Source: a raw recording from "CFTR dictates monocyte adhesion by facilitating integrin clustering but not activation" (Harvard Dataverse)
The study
The authors ask how the chloride channel CFTR, mutated in cystic fibrosis, affects monocyte adhesion and the integrins that mediate it. This assay films monocytes under flow in a chamber described in the paper as coated with P-selectin and ICAM-1.

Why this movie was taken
It is one of many recordings from three experiment days, with or without the chemokine CCL2 and with 0, 10 or 50 µM CFTR inhibitor, made to compare conditions. Here CCL2 is present and the inhibitor is 10 µM (compound and timing not recorded); nothing is recorded as added during the movie. Cell source is not recorded for this assay; other folders use human blood monocytes. Single greyscale transmitted-light panel with DIC-like relief; no fluorescence, so integrins cannot be seen. Dark bands at top and bottom appear to be channel walls. Flow is inferred to run right to left; shear stress and time since perfusion began are unknown. 512 x 512 px, about 0.97 µm per pixel (inferred); 30 raw frames 0.1 s apart (inferred), 0 to 2.9 s, without registration or shading correction. 'Adherence' names the assay, not each cell's behaviour. Cell density differs between fields, and this short clip has no untreated control beside it.

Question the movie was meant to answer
With CCL2 and 10 µM CFTR inhibitor, which monocytes stay in place and which move under flow, and how?

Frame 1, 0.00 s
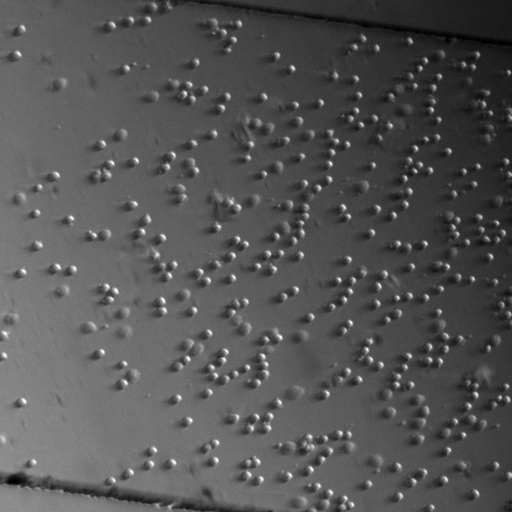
Monocytes are being filmed on a flow-chamber floor that stands in for inflamed vessel wall. P-selectin binds PSGL-1 on the cell through fast-forming, fast-breaking bonds, which normally slow a passing monocyte into rolling. CCL2, acting through its receptor CCR2, then sends inside-out signals that shift integrins such as LFA-1 and Mac-1 toward high affinity for ICAM-1 and gather them into clusters, so the cell arrests against drag. The experiment asks whether CFTR supports that integrin step. Work on CFTR-deficient monocytes reports poor integrin clustering with normal activation (PMC13685610), so 10 µM inhibitor might be expected to leave more cells rolling or detaching, but this clip alone cannot make that comparison.

At this moment the floor already carries several hundred cells, more densely toward the inferred upstream end. Most are compact, round and sharply relieved, roughly 8–10 µm across, with little sign of the flattening that follows firm adhesion. A minority are broader and flatter in contrast; they may be spreading, damaged or a different cell type, or simply lie outside the focal plane. Many cells sit in short chains and clusters, perhaps because bound cells help capture others, though settling or clumping could do the same. One frame cannot separate arrested from rolling cells; only displacement over time can.

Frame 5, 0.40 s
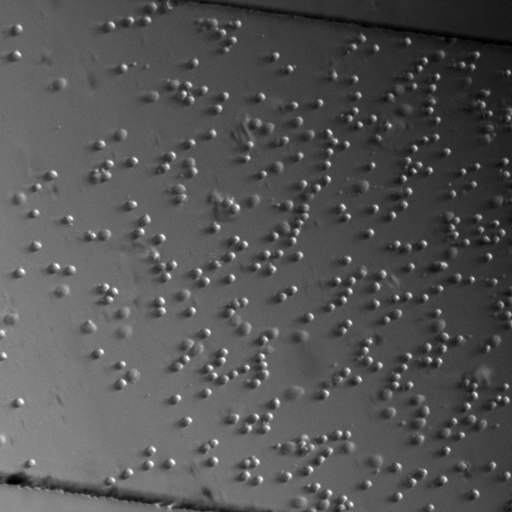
Most of the compact monocytes are rolling very slowly rather than standing arrested. About four in five of the sharply relieved cells, single or in chains, have moved toward the inferred downstream end, typically by only 0.4–1 µm in 0.4 s, or 1–2.5 µm/s. Broader, flatter cells and the channel walls stay put, so this is not stage drift. Creep this slow fits P-selectin–PSGL-1 bonds breaking at the rear and reforming at the front; freely carried cells would normally go much faster, and neutrophils rolling on P-selectin have been timed at about 5 µm/s (PMC4928115).

A few cells break the pattern. In the mid-channel chain, one slips about 4 µm in the first 0.2 s and then slows again, as if a tether had failed and been replaced.

The flat cells' immobility supports their being attached, probably spread, rather than drifting out of focus; whether active integrins hold them is unknown. One round monocyte beside a flat cell in a cluster is gone within the first 0.1 s, while its neighbours remain. It probably lost its last bonds and was swept off, although it may have been only briefly touching there.

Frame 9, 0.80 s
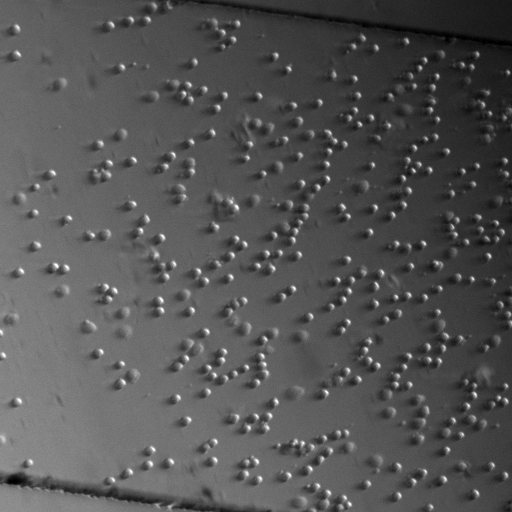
Almost all the compact monocytes keep rolling, and speed rather than state separates one from the next. The typical cell advances only about 0.6 µm in 0.4 s, so it can look still beside a faster one; about four in five of the compact cells nevertheless move, while the flat cells do not. The upright-looking trio downstream creeps in this way, each cell by less than 1 µm. One cell covers about 6 µm, most of it within 0.1 s, and closes on a neighbour that advances little. Neighbours sharing similar flow thus differ in how well they grip, probably because bond number, PSGL-1 tethers or integrin engagement vary from cell to cell. Meeting slower cells also offers a way for chains to grow, alongside secondary capture.

Rollers also run onto flat cells. In a cluster near the lower wall, a compact cell slides about 10 µm downstream, mostly between 0.4 and 0.6 s, and the flat cell in its path is no longer distinguishable; it has probably been covered, though it could have been displaced. On the denser upstream side, another compact cell moves about 7 µm onto a flat one at a steady 15–20 µm/s. Other flat cells hold. Nothing here isolates the inhibitor's effect.

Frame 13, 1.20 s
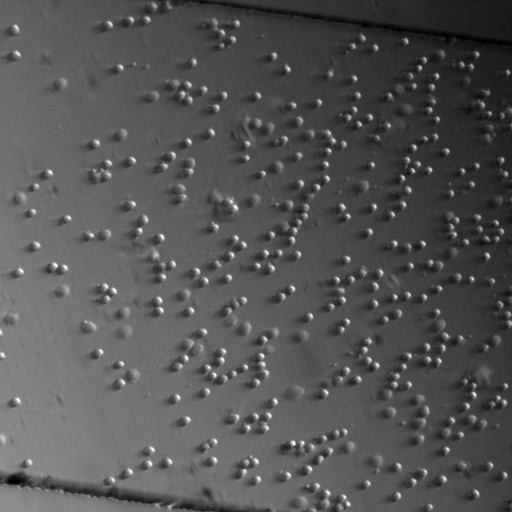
Slow rolling is interrupted by an occasional slip, as expected if P-selectin bonds hold a monocyte until its rear tethers fail. The clearest case is a compact cell midway along a mid-channel chain: it barely moves until about 1.0 s, then slips roughly 7 µm downstream by 1.2 s and looks blurred, while its chain neighbours advance about 1 µm or less. It probably lost a load-bearing tether; in neutrophils on P-selectin, breaking a single tether produces just such a forward jump (PMC4928115). This shows that a cell's stillness over a few tenths of a second need not mean arrest.

Such slips are rare. Most rollers advance only about 0.4–1 µm in this 0.4 s. On the denser upstream side, the compact cell that had covered a flat one moves about 6 µm farther and comes clear on its downstream side, leaving the flat cell in place. It has passed over or along that cell, so this contact gave no lasting anchorage. Broad, flat cells hold, as do a few compact ones, the latter perhaps by integrin–ICAM-1 bonds, though longer-lived selectin tethers could also do so.

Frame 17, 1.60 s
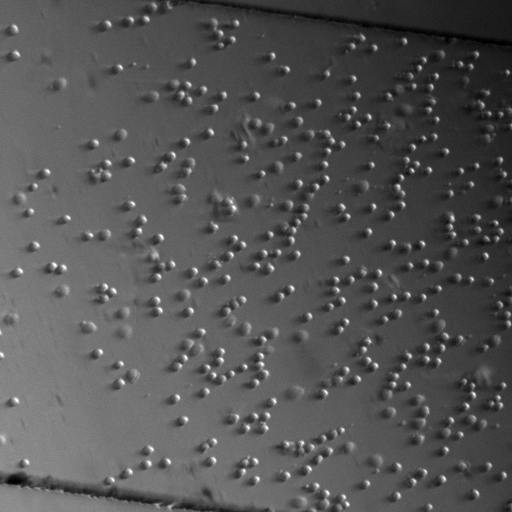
Fast slips continue on a background of slow rolling, and they show how a released monocyte can be slowed again. In a chain on the denser upstream side, a compact cell barely moves until 1.3 s, smears at 1.4 s, then lies about 9 µm farther downstream by 1.5 s beside slower chain cells. It covered about 6–7 µm in a single 0.1 s, dozens of times the usual creep. The chain cell that slipped at mid-channel has meanwhile dropped back to a slow creep from 1.3 s. Probably a load-bearing P-selectin tether failed in each, and fresh bonds or neighbours checked them; these frames cannot say which.

Below this upstream chain, another compact cell rolls about 5 µm until it overlaps a flat cell that does not move. In the cluster near the lower wall, the edge of the flat cell that had been covered shows again by 1.6 s as the compact cell over it slides on. Both support rollers riding over flat cells, though the flat cells' own grip is still unexplained.

Most other rollers creep about 0.4–1 µm in 0.4 s. Slow rollers and stationary flat cells thus coexist, but I see no roller clearly converting to lasting, integrin-type arrest.

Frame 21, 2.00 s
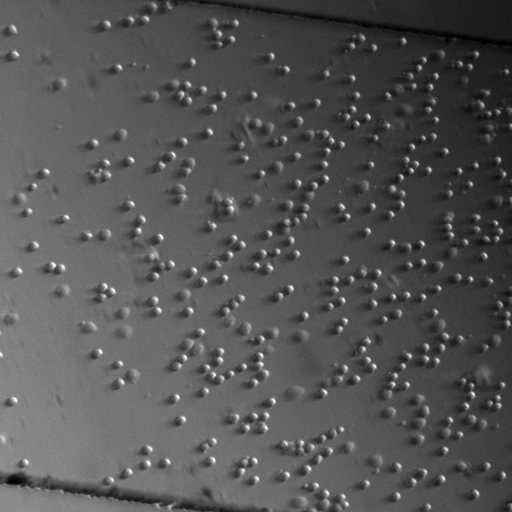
Rolling monocytes keep creeping, and contact with another cell neither reliably holds them nor blocks their path. In the mid-channel chain, a compact cell meets a broad, flat neighbour, and the pair looks merged and blurred at 1.8–1.9 s. By 2.0 s the compact cell is distinct again after travelling roughly 10 µm, about as far sideways as downstream. The flat cell stays put and the roller is deflected toward its flank, so it has probably squeezed along the edge or climbed over it, perhaps leaving the focal plane briefly. Whether PSGL-1 on one monocyte grips selectin on the other, or the cell is simply pushed across, cannot be seen.

In a chain nearer the upstream side, one cell slides about 5 µm out of line while its neighbours shift 1 µm or less, again showing that a chain need not move as a unit. The downstream trio does not move as a unit either: its lowest cell rolls about 2.5 µm while the other two shift less than 1 µm. Most rollers advance only about 0.4–1 µm. I see no clear detachment here, and no compact cell spreading; 0.4 s is short for the latter.

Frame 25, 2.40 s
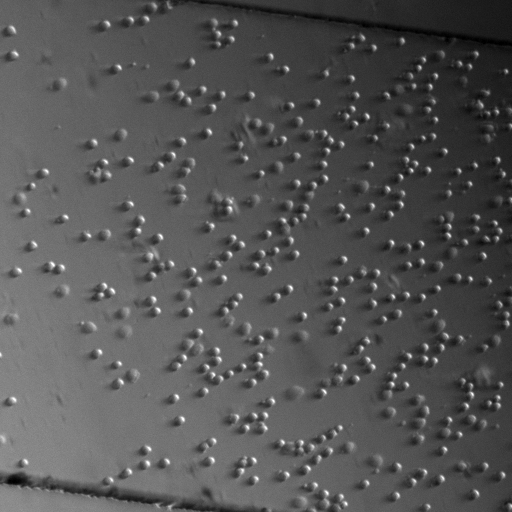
Monocytes keep rolling over or around attached cells, and now one leaves a cluster. On the denser upstream side, a compact cell comes out on the downstream side of a flat cell at 2.1 s and lies about 8–9 µm beyond it by 2.4 s; the flat cell has not moved. It is most likely the roller last seen moving onto that cell from upstream, so the passage took about half a second. In the mid-channel chain, the cell that met a flat neighbour edges only about 3 µm farther along its flank and still touches it. Contact with a flat cell therefore seems to slow or deflect rolling for varying times, without visibly converting it to lasting arrest.

In a cluster near the upper wall, one compact monocyte is present at 2.1 s and gone at 2.2 s, while its neighbours hold or creep. Its bonds probably failed and flow carried it off, although it could be hidden over the adjacent flat cell, directly in its path.

Most rollers creep about 0.4–1 µm in 0.4 s, a few chain cells slip 4–5 µm, and the flat cells stay. With no untreated comparison, this mixture cannot be assigned to CFTR inhibition.

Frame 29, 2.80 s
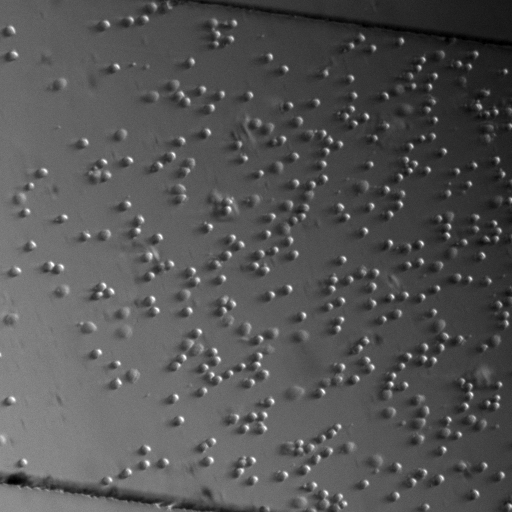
A released monocyte can be caught again without touching another cell, which suggests that its own bonds to the floor can suffice. An isolated compact cell on the sparser downstream side barely moves until 2.5 s, smears at 2.6 s, then lies about 7–8 µm farther downstream and stays there from 2.7 to 2.8 s. A cell beside the flat neighbour in the mid-channel chain likewise slips about 11 µm by 2.7 s and pauses on open floor. Probably a load-bearing P-selectin tether failed and new bonds formed; a brief integrin contribution cannot be excluded.

Contact may still help: in a short chain of three, the rearmost cell travels about 13 µm after 2.6 s, passing over or around its neighbours, and lies against them by 2.8 s, still blurred. In the cluster near the lower wall, the compact cell that had been creeping over a flat cell is gone between 2.4 and 2.5 s, and the flat cell beneath it remains. The roller has probably detached, so its long contact with an immobile cell did not secure it.

Most others creep about 0.4–1 µm. These pauses are too short to call arrest, and the inhibitor's contribution remains unresolved.

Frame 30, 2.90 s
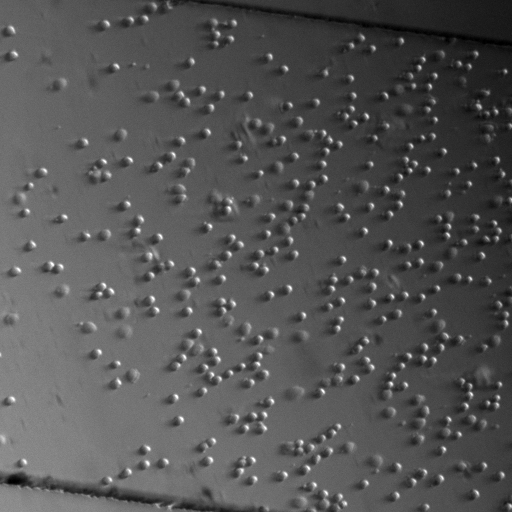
A slip is still winding down as the clip ends. In the compact cluster of three at mid-channel, the monocyte that came over its two neighbours moves another 3–4 µm, mainly downstream, and is sharp again at 2.9 s, while those neighbours hold. That is roughly 35 µm/s, well above the usual creep but slower than the more than 100 µm/s it reached just before. New bonds, or drag against its neighbours, are probably slowing it, but one frame cannot show that it will stay.

Most other cells move less than 0.3 µm, which says little: a typical roller here creeps at 1–2.5 µm/s and would advance only 0.1–0.25 µm in this time. I see no clear new detachment or spreading.

Over 2.9 s, a majority of slow rollers, rare slips with renewed slow rolling, a few probable detachments and a stationary minority made up mainly of flat cells coexist. That is consistent with selectin bonds carrying the rollers and perhaps integrins anchoring some holders, but it shows neither molecule directly, and whether CFTR inhibition shifted the balance needs matched controls and longer tracks.

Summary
Rolling balances drag against P-selectin–PSGL-1 bonds that break and reform; CCL2 normally adds integrin activation and clustering, letting ICAM-1 bonds stop the cell. From 0 to 2.9 s, slow rolling dominated. About 250 of roughly 345 cells followed moved downstream by at least 1 µm, typically about 5 µm in all (1.8 µm/s), and at a steady rate through the clip; isolated cells on the sparser downstream side went farther, mostly 6–10 µm. Fast slips were rare: only about a dozen cells covered more than 2 µm in a single 0.1 s, notably at 1.0–1.3, 1.3–1.5 and 2.5–2.8 s, probably as load-bearing tethers failed, and creep resumed as new bonds formed. Broad, flat cells stayed put, as did a few compact ones. Probable detachments came by 0.1, 2.2 and 2.5 s. No new cell was seen to land from the flow, and no roller clearly converted to lasting arrest.

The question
Partly answered. Shape largely predicts behaviour: nearly nine in ten of the sharply relieved, compact cells moved, alone or in chains, whereas the stationary cells are mostly broader and flatter. Most movers crept throughout; a few slipped and slowed again (0.0–0.2, 0.4–0.5, 1.0–1.5 and 2.4–2.9 s) or probably detached. Staying put for 2.9 s does not prove integrin-mediated arrest, because a paused roller can look identical. The movie shows neither selectin nor integrin bonds. Other recordings from the same day urge caution: in two fields without CCL2 or inhibitor most cells also crept, by a median of about 5–6 µm, while in two other fields given CCL2 and 10 µM inhibitor more than half of the cells, and in one nearly nine in ten, stayed still. Those fields are sparser, so one field cannot show whether CFTR inhibition increased rolling or weakened arrest.

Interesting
First, flat cells hold while compact monocytes apparently cross or skirt them without lasting capture. One passed in about half a second; another crept over a flat cell near the lower wall for nearly two seconds before it was lost. The flat cells may be spread monocytes or another cell type that offers rollers little extra adhesion. Their immobility is clear; their identity is not. CD14 staining with interference-reflection imaging of the contact area would help.

Second, several slips end after about 4–13 µm, sometimes on open floor. This could reflect tether failure followed by rapid selectin rebinding; in neutrophils on P-selectin, breaking a tether gives a similar forward jump (PMC4928115). The slips are clear, the mechanism uncertain, and a preferred step length unproven. High-speed tracking with PSGL-1 or integrin blockade would separate the contributions.

Third, many chains lie obliquely or across the inferred flow, and their members move independently. Secondary capture classically makes strings along flow, so hydrodynamic interactions, settling or uneven coating may contribute. I am moderately sure of the pattern, not its cause. Filming from the start of perfusion at several cell densities, with the coating mapped, would test this.

